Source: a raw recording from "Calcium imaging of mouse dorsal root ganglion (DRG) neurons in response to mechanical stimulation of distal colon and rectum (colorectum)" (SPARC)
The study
The authors image DRGs ex vivo, still connected to the colorectum, while applying distension, mucosal shear and then chemicals to the gut, to characterise colorectal sensory neurons and map where they lie across thoracolumbar and lumbosacral ganglia.

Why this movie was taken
It is one of many recordings, collected to cover ganglia, focal layers, stimuli and animals; nobody chose it for what it shows. T12 ganglion, male mouse, 25.8 weeks, zymosan group (not explained in the record). VGLUT2 sensory neurons express GCaMP6f (brighter when calcium rises); widefield. The stimulus, read from the file name, is fluid flow along the colorectal lining; onset times are not recorded. Top: fluorescence, reduced in size. Bottom: same field, aligned, each spot's rise over its baseline relative to its surroundings (black none, white 6%), lightly smoothed; it hides field-wide changes, and focus shifts, movement or debris can light it up. Rings or crescents there when tissue shifts are probably dust. 175 frames, 0 to 34.8 s, one kept in 12, so brief events can be missed. Scale not recorded; the record's pixel size and frame rate do not fit this file. Only a small share of a ganglion's neurons serve the colon.

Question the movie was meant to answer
Do any neurons in this ganglion change calcium during the recording with mucosal shear, and if so which, when and how?

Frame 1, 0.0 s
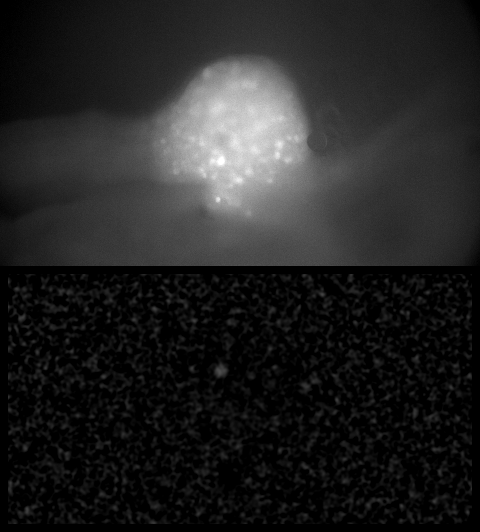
This T12 ganglion holds the cell bodies of sensory neurons, each with a single axon that splits into a peripheral branch, reaching the gut in the few that serve the colon, and a central branch toward the spinal cord. In mouse tracing, T12 somata serve mainly the proximal colon, with only a few scattered cells for the distal colon (PMC11263295). When force along the colorectal lining opens mechanically gated channels in a sensitive ending, spikes travel up the axon. If they invade the soma, voltage-gated calcium channels open there and GCaMP6f brightens. In lumbosacral DRG the reporter fell fast enough to separate single spikes up to 4 Hz (PMC6513768), so it should fade within about a second of a brief burst. The experiment asks which somata, if any, report fluid shear this way.

The ganglion bulges from fainter nerve and surrounding tissue. Compact somata are sharp in its lower half and along the stalk below, while the domed part glows diffusely from neurons out of focus. Steady brightness alone does not show firing, since it also depends on reporter amount, resting calcium and depth.

Most neurons sit near baseline. One weak, rounded rise, well below the 6% ceiling, lies inside the domed part, above the brightest soma rather than on it. It is probably a slightly out-of-focus neuron with raised calcium, either spontaneously active or finishing an earlier transient, but a single frame cannot exclude drift, and shear onset is unknown.

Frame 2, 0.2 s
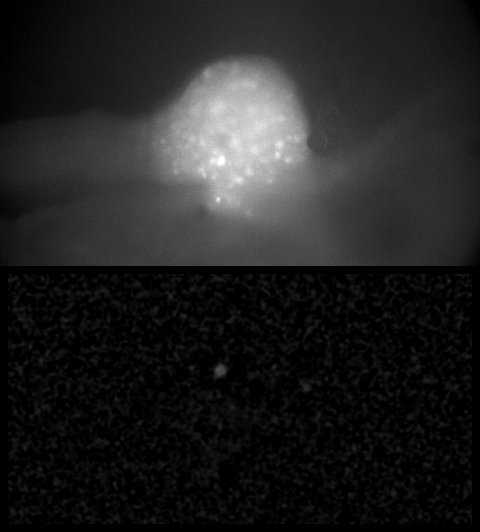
The same neuron in the domed part keeps its modestly raised calcium. Its rounded rise stays in place at about the same strength, and the slightly cleaner outline is within what falling background flicker would produce. Persistence across two sampled frames makes random noise unlikely. It also fits GCaMP6f, which stays bright for a few tenths of a second or more after spikes, so a steady level over 0.2 s cannot separate continued firing from slow clearance of calcium that entered earlier. A small focus offset from the baseline could also hold a spot bright like this.

A second, much fainter patch lies at the ganglion's margin, close to the round dark object beside it. Slight movement of that edge probably explains it better than a neuron firing. No other soma rises clearly above the flicker, so there is no sign of a group of neurons being recruited by shear.

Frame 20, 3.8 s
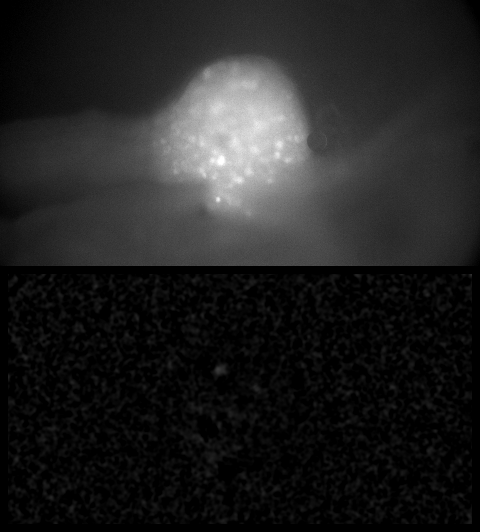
A second neuron has probably begun firing while the first loses its raised calcium. The new one lies in the central dome, well away from the first, on the side facing the round dark object. It is at rest until about 2.4 s and then climbs steadily to about 4% above its resting brightness by 3.8 s. A build-up lasting more than a second suggests repeated spikes, since GCaMP6f would peak within a few tenths of a second of one brief burst. The lower panel shows this only faintly.

The first dome neuron falls from a little over 2% to about 1%, with no fresh upward step. A loss this slow outlasts GCaMP6f's own decay after a brief burst, so either spiking is tapering off or the soma is clearing a large load slowly, with pumps and mitochondria probably sharing the work. One cell rising while the other falls argues against a shared focus drift, and the ganglion barely moves.

The patch at the ganglion's margin has gone, which fits edge movement or noise rather than sustained firing. Faint mottling around the sharp somata and stalk stays within the flicker. Nothing yet ties either neuron to shear.

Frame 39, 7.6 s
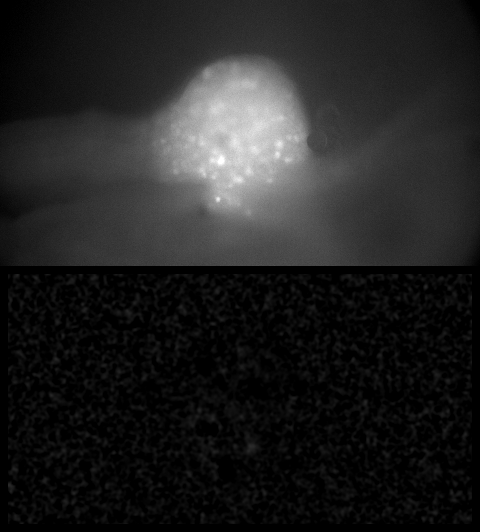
The two active dome neurons both return to rest, ending what were probably two separate bouts of firing. The one facing the round dark object holds its rise near 4% until about 4.8 s, then declines to rest by about 7.4 s. The plateau suggests that spikes kept topping up its calcium, and the slow fall suggests that they became sparse before they stopped.

The first neuron's remaining rise fades into the flicker by about 7.0 s. A small recovery near 6.0 s is no larger than the flicker, so it does not show renewed firing. Tapering low-rate spiking and slow clearance of a large calcium load both still fit.

Another faint, rounded rise grows gradually from about 5 s near the sharp somata at the ganglion's lower edge, below and to one side of the brightest soma. It reaches about 1.5% by 7.0 s and persists at 7.6 s. It could be a deeper neuron gaining calcium, but a change this weak and slow cannot exclude local tissue movement. None of these changes can be tied to shear.

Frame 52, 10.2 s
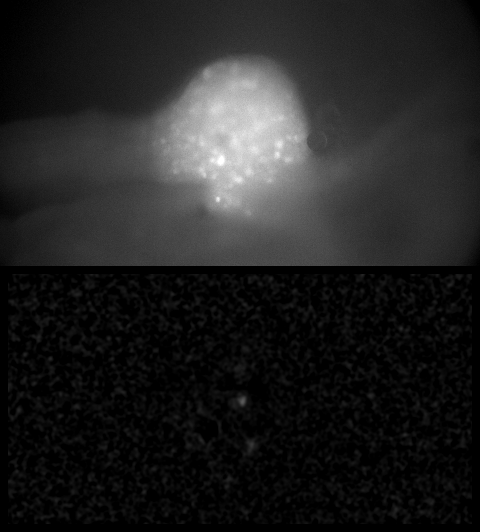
A neuron in the stalk is gaining calcium strongly, and a central dome neuron more weakly. The stalk cell lies just below the stalk's brightest soma. It leaves rest at about 7.4 s and climbs smoothly to about 8% by 10.2 s. GCaMP6f would peak within a few tenths of a second of one brief burst, so a climb lasting nearly three seconds suggests repeated spikes adding calcium faster than the soma clears it. The fluorescence itself shows this compact soma brightening. The lower panel barely does, probably because its baseline for this spot is set too high.

The central dome neuron, above and to one side of the brightest soma, rises from about 9 s to nearly 3% by 10.2 s, again as a build-up. It lies several cell widths from the neuron active at the start, so it is a different cell.

The candidate at the lower edge persists near 1.5%. A faint patch in the upper dome is less convincing. Thin rims beside the brightest soma suggest slight movement, but the ganglion as a whole hardly shifts, so movement explains neither compact rise. Without a known shear onset, this could be evoked or spontaneous firing.

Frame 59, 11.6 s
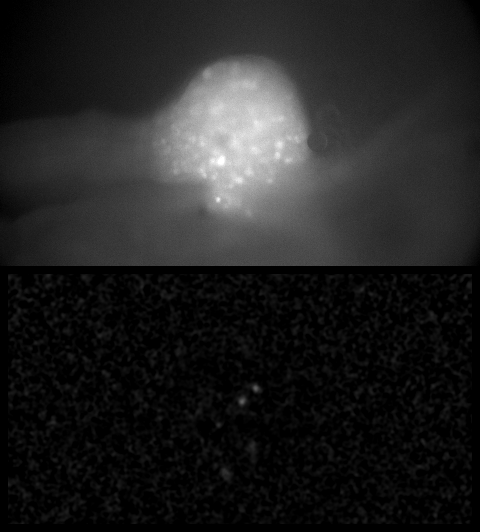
The dome neuron facing the round dark object has begun a second, stronger bout of firing. It lies close to the central one, slightly farther from the brightest soma, at the very spot that was active near 4 s. It leaves rest at about 10.8 s and is near 5.5% by 11.6 s, which fits GCaMP6f reporting spikes invading the soma. The two neighbouring rises are separate, so this is not the central cell's glow spreading.

The central neuron keeps its calcium raised for the whole interval, longer than one brief burst would, so spiking has probably continued. The stalk neuron finishes its climb and levels off near 9% from about 11 s, as expected if spiking now balances clearance.

Right beside the brightest soma, a small neuron starts to gain calcium from about 11 s and is up by 2–3% at 11.6 s. The lower-edge candidate dims and becomes more diffuse, and a tiny spot on the brightest soma may be residual movement.

The staggered starts could reflect different shear thresholds or independent spontaneous firing.

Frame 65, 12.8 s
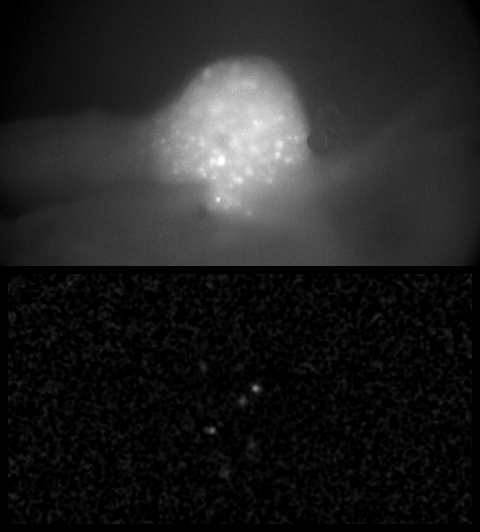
The two neighbouring domed-part neurons are now diverging. The central neuron's calcium drops from 11.6 s and then stays low but above baseline, so its firing has probably slowed while clearance pulls calcium down. The neuron farther from the brightest soma strengthens to about 7% and holds through 12.8 s, which suggests continued spiking rather than one brief burst. Opposite courses in such close cells argue against a shared focus shift. The stalk neuron keeps its plateau near 9%.

The small neuron right beside the brightest soma continues to climb, to about 5% by 12.8 s. Its shape becomes two-lobed from about 12.6 s because a spot on its outer side, away from the brightest soma, rises by 1–2%. That could be a second small neuron beginning to gain calcium. The steady climb and the very small tissue movement make displacement a weaker explanation, although the bright edge keeps it possible.

A faint patch in the upper dome appears from about 12.4 s at 1–2%, and the lower-edge patch stays faint. Only a few scattered cells change, and none can yet be tied to shear.

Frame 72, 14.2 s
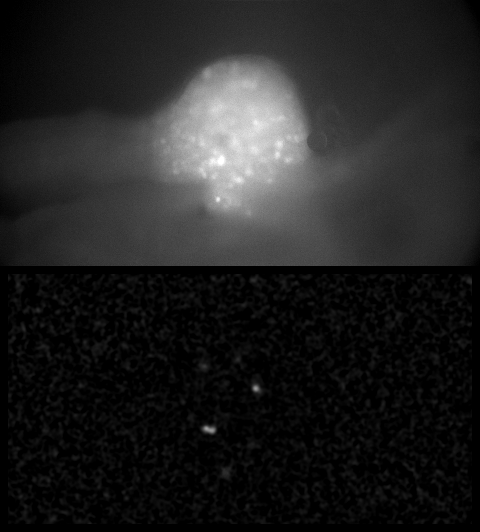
The central domed-part neuron has nearly returned to baseline. Its residual calcium shrinks and is barely visible from 13.6 s, as expected if spiking stopped and clearance caught up. Its neighbour farther from the brightest soma keeps a strong, compact rise near 7% throughout, about three seconds after this bout began, so spikes are probably still topping up its calcium. The stalk neuron likewise holds near 9%, now for about three seconds.

Beside the brightest soma, the two lobes now behave separately. The nearer lobe gains only a little, while the farther one sits at 1–2% and then jumps by about 4% in a single 0.2 s step at 14.2 s, matching its neighbour. A jump this abrupt fits a burst of spikes in one small cell, and favours two adjoining neurons over displacement of the bright edge.

The upper-dome patch has persisted in one place at about 2%, so a weakly active or deeper neuron is more plausible than before. The lower-edge candidate fades.

Most starts now fall within about seven seconds, after a quieter opening. That loose cluster could follow a slowly building flow, but no sharp common onset points to shear.

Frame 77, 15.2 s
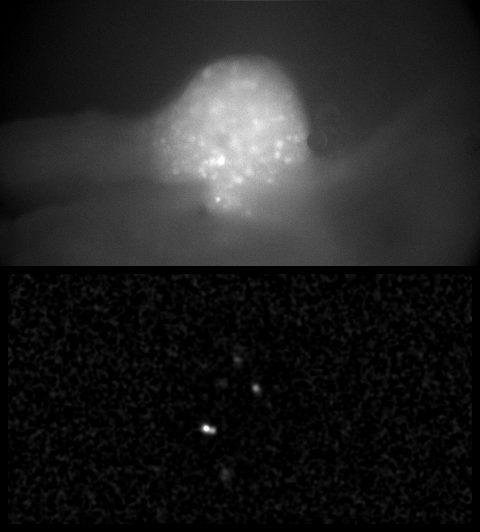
The farther of the two small neurons beside the brightest soma is probably now firing hard. About half its climb comes in the first few tenths of a second, and the rest builds until 15.2 s, when the lower panel reaches its 6% ceiling while the fluorescence itself is up about 11%. One brief burst should have peaked by then and begun to fade, so a ramp lasting about a second suggests repeated spikes whose calcium adds up faster than it is cleared. The nearer neuron stays roughly level. Both keep their positions while their levels separate, which strengthens the two-cell reading and makes displacement less likely.

The long-active domed-part neuron holds near 7% and the stalk neuron near 9%, so both are probably still spiking. A small cell nearer the dome's crest brightens to about 3% at 14.8 s and then fades, a plausible weak transient. Another dome cell, roughly above the brightest soma, gives a rise of about 1.5% at 14.4–14.8 s and then weakens, and the upper-dome patch dims without being lost.

More cells are now changing than at the start, but their staggered timing still cannot separate shear from spontaneous firing.

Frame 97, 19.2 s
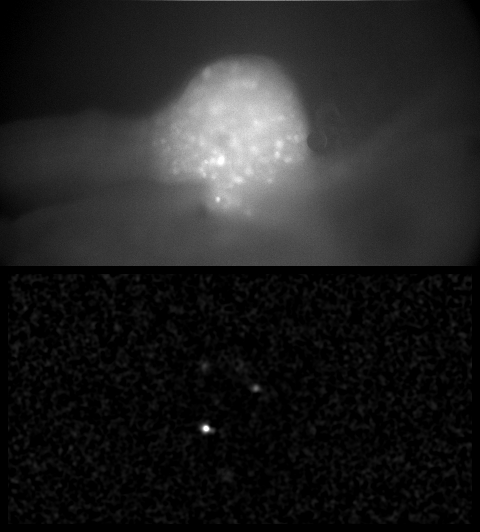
The farther small neuron beside the brightest soma is holding its calcium very high, probably through sustained spiking. Beneath the panel's ceiling, its fluorescence reaches about 12% above rest by 16 s and then stays level, so calcium entry and clearance look balanced rather than still building. GCaMP6f would fade visibly after one burst, although slow clearance of a large load could contribute. Its nearer neighbour loses roughly half its rise. These different courses at fixed positions further support two cells rather than displacement.

The stalk neuron keeps a similar plateau, easing only from about 9% to 8.5% some ten seconds after its climb began; its fading in the lower panel comes from the baseline used there. The long-active domed-part neuron eases from about 7% to 6%, which suggests slightly slower firing that has not stopped.

The upper-dome patch recovers to about 2% from 17 s in the place where it first appeared, perhaps a weakly active deeper neuron. The weak rise in the dome cell above the brightest soma returns briefly around 16–17 s and is gone by about 18.6 s.

Prolonged firing in three cells could follow steady shear, but the staggered onsets still do not establish that.

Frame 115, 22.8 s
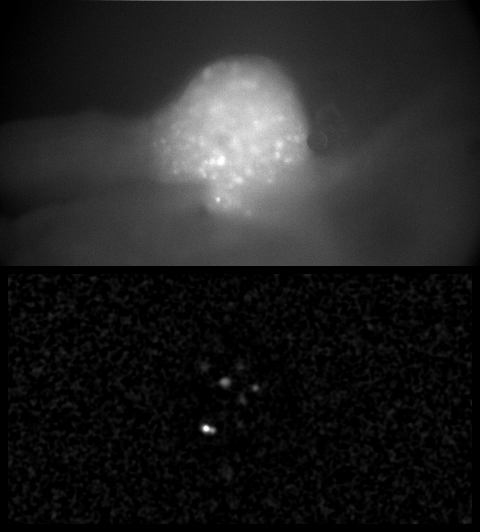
The dome neuron roughly above the brightest soma is probably firing again, and more strongly. It gave a weak rise at 14–18 s, leaves baseline at about 20.8 s and reaches about 3.5% by 22.4 s, a build-up that fits repeated spikes. It lies more than a cell's width from the neuron active at the start, so the two are neighbours and not the same cell.

The central neuron also restarts. A rise at exactly its earlier position begins at 19.6 s, peaks near 3% around 20.4 s and then eases without clearing. Near the dome's crest, another cell brightens within about 0.4 s, peaks at 19.6–19.8 s and fades over the next second or so, the clearest example here of what one short burst should look like.

Beside the brightest soma, the farther small neuron stays near 12%, while its nearer neighbour regains calcium until it is again a distinct lobe. Renewed spiking is likely, although glow from the bright cell may add to it. The stalk neuron holds above 8% and the long-active dome neuron near 6%.

Cells that fire, pause and restart suggest irregular ongoing activity. With separate onsets again, I still see no common shear response, though varied shear thresholds remain possible.

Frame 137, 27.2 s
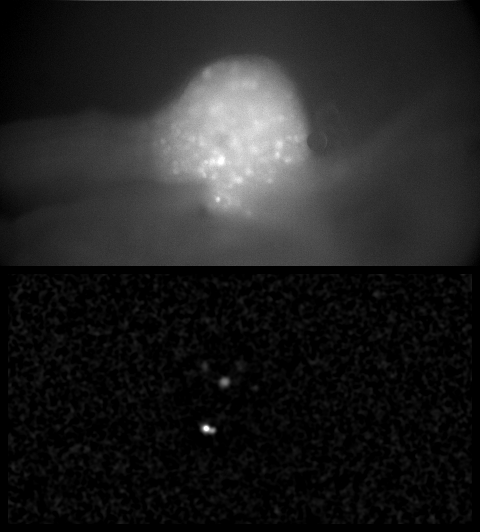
The long-active dome neuron is firing more weakly but has not stopped. Its fluorescence falls from about 6% to 4% above its true rest by 27.2 s, some 16 s into this bout, so spikes are probably still arriving at a lower rate. It looks almost lost in the lower panel only because the baseline there includes part of its activity.

The neuron above the brightest soma instead strengthens slightly, from about 3.5% to over 4%, with only small dips. One burst would have faded, so continued spiking is likely. These opposite courses again argue against a shared focus shift. The central neuron loses most of its remaining calcium by about 27 s, ending a second bout of roughly seven seconds. A small soma beside the brightest one, on the side away from the active pair, shows a slow rise to about 2% at 23.6 s and fades.

The farther small neuron stays near 12%, its nearer neighbour remains a distinct lobe, and the stalk neuron holds above 8%, so three cells have now kept calcium high for 12 s or more. One upper-dome patch persists near 2% and could be a deeper, weakly active cell.

Sustained firing could follow steady flow, but the separate starts and stops fit ongoing spontaneous activity equally well.

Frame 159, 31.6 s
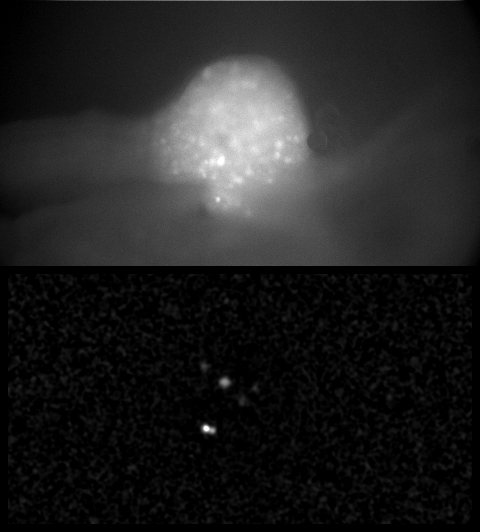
The ganglion's main active neurons keep firing while weaker ones wax and wane. The cell above the brightest soma holds a compact rise near 4.5% about ten seconds after its onset, so spikes are probably still replacing the calcium it clears. Beside the brightest soma, the farther small neuron has stayed near 12% for about 16 s and its neighbour remains a distinct lobe. The stalk neuron is the longest of all, holding about 8% some 20 s after it levelled off.

The long-active dome neuron swells modestly, from about 4% to just over 5% around 29–30 s, then slips back. It never reached rest in between, so this looks like a change in firing rate within one long bout rather than a restart. A faint rise at the central neuron's position, up to about 1.5% near 29 s and nearly 2% by 31.6 s, may be that cell restarting, but it is close to the flicker. The upper-dome patch stays near 2%.

These independent courses resemble irregular ongoing firing more than a shared response. Without a known shear onset, steady flow cannot be excluded as the drive for the sustained cells.

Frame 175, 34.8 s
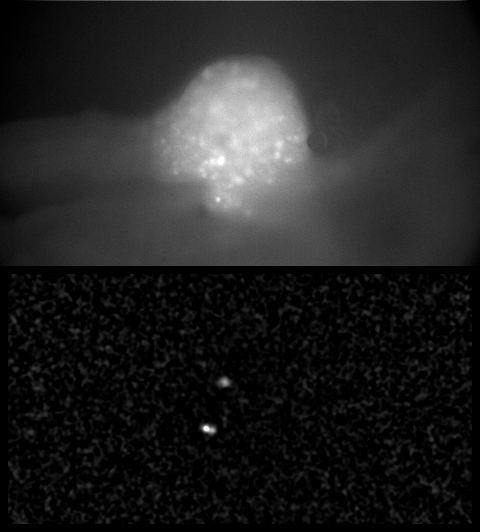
The ganglion ends the recording with four neurons still clearly holding raised calcium. The farther small neuron beside the brightest soma stays above 11%, nearly 20 s after it levelled off, and its neighbour remains a distinct lobe. The cell above the brightest soma keeps its rise about 13 s after onset. The stalk neuron remains about 8% up, some 24 s after reaching its plateau. GCaMP6f would have faded after a single burst, so repeated spiking is likely, although slow clearance could contribute. The small tissue movement makes a lasting focus offset unlikely.

The long-active dome neuron now winds down. Its fluorescence falls from about 4% to 2% after 32 s, ending or nearly ending a bout of more than 20 s. The central neuron wavers between 1 and 2%, and the upper-dome patch stays near 2%. Flicker rises at 34.8 s, so faintness in that frame does not show that firing stopped.

So a handful of neurons probably changed calcium, most starting between about 7 and 15 s, with bouts lasting from one to more than 25 s. That resembles irregular spontaneous firing. Steady shear could still drive the sustained cells, but without its onset, or proof that they serve the colon, the movie cannot show it.

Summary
Sensory neurons of this T12 ganglion report spikes that invade their somata as calcium entry, which GCaMP6f shows as brightening that fades once firing stops. Most somata stayed near baseline. One dome neuron began with raised calcium and lost it by about 7.0 s. Another gave a weak bout at 2.5–7 s, then a strong one from about 11 s that eased after 20 s and wound down only after 32 s. A stalk neuron climbed from 7.4 s to about 9% by 11 s and held to the end; the lower panel nearly hides it, because a cell active for most of the movie raises its own baseline there. A central neuron fired at 9–13 s and again at 19.6–27 s.

Beside the brightest soma, two adjoining small neurons followed. The nearer rose from about 11 s, dipped near 19 s and recovered. The farther stirred at 12.6 s, jumped at 14.2 s and stayed near 12%, beyond the 6% ceiling. A dome cell above the brightest soma rose weakly at 14–18 s, then from about 21 s to 34.8 s; it is a neighbour of the neuron active at the start. Long plateaus probably mean repeated spiking balancing calcium clearance.

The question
Partly answered. Some neurons probably do change calcium: the stalk neuron (7.4 s to the end), the central neuron, the long-active dome neuron (2.5–7 and 11–34 s), the small pair (from 11 and 12.6 s to the end) and the cell above the brightest soma (mainly 21–34.8 s). Frames at 14.2, 22.8 and 34.8 s show most of them against 7.6 s, the stalk cell best in the fluorescence itself. Compact rises at fixed places, different time courses and very little tissue movement argue against displacement.

Whether shear caused any change is not answered. For it, most starts fall loosely between 7 and 15 s, and the stalk neuron, the farther small neuron, the central neuron and the long-active dome neuron show no sustained rise in two recordings of this field with probable distension. That is what purely mucosal afferents, which answer flow and not distension, would do (PMC6513768). Against it, the stalk neuron and the pair show no comparable rise in another shear recording focused on a neighbouring layer, and other neurons rise and fall at scattered times in those recordings too. Onset is unknown, and no cell is shown to serve the colon.

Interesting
1. The two small neurons beside the brightest soma start within about 3 s of each other, then diverge. One may excite the other through shared satellite glia or released ATP, or their timing may be coincidence. Neurons coupled by gap junctions to glia around neighbouring neurons were absent in 3-month mice and found in 3–23% of neurons at 8–24 months (PMC9916822); this mouse is about 6 months old. Confidence is low, since glow spills between them. Confocal imaging with gap-junction or purinergic blockers would test it.

2. The stalk neuron and the farther small neuron hold very high calcium for about 20 s or more. Colorectal afferents near threshold usually give only a few spikes during seconds of stimulation (PMC6513768), so these may be strongly driven, spontaneously active or not colonic. Intracolonic zymosan does make the mouse colorectum hypersensitive (PMC3477568), but this record does not say how it was given. I am fairly sure the rises persist, but unsure why. Patch recording during imaging, with vehicle animals compared, would help.

3. The dome neurons hold plateaus of different lengths, and the central cell, the long-active cell and the cell above the brightest soma each fire again where they fired before. This suggests ongoing activity independent of the gut, with moderate confidence in the separate timing and restarts but low confidence in the source. Longer recordings with no flow, repeated timed flow, and blocked nerve conduction would show whether bouts arise in the ganglion or the colon.

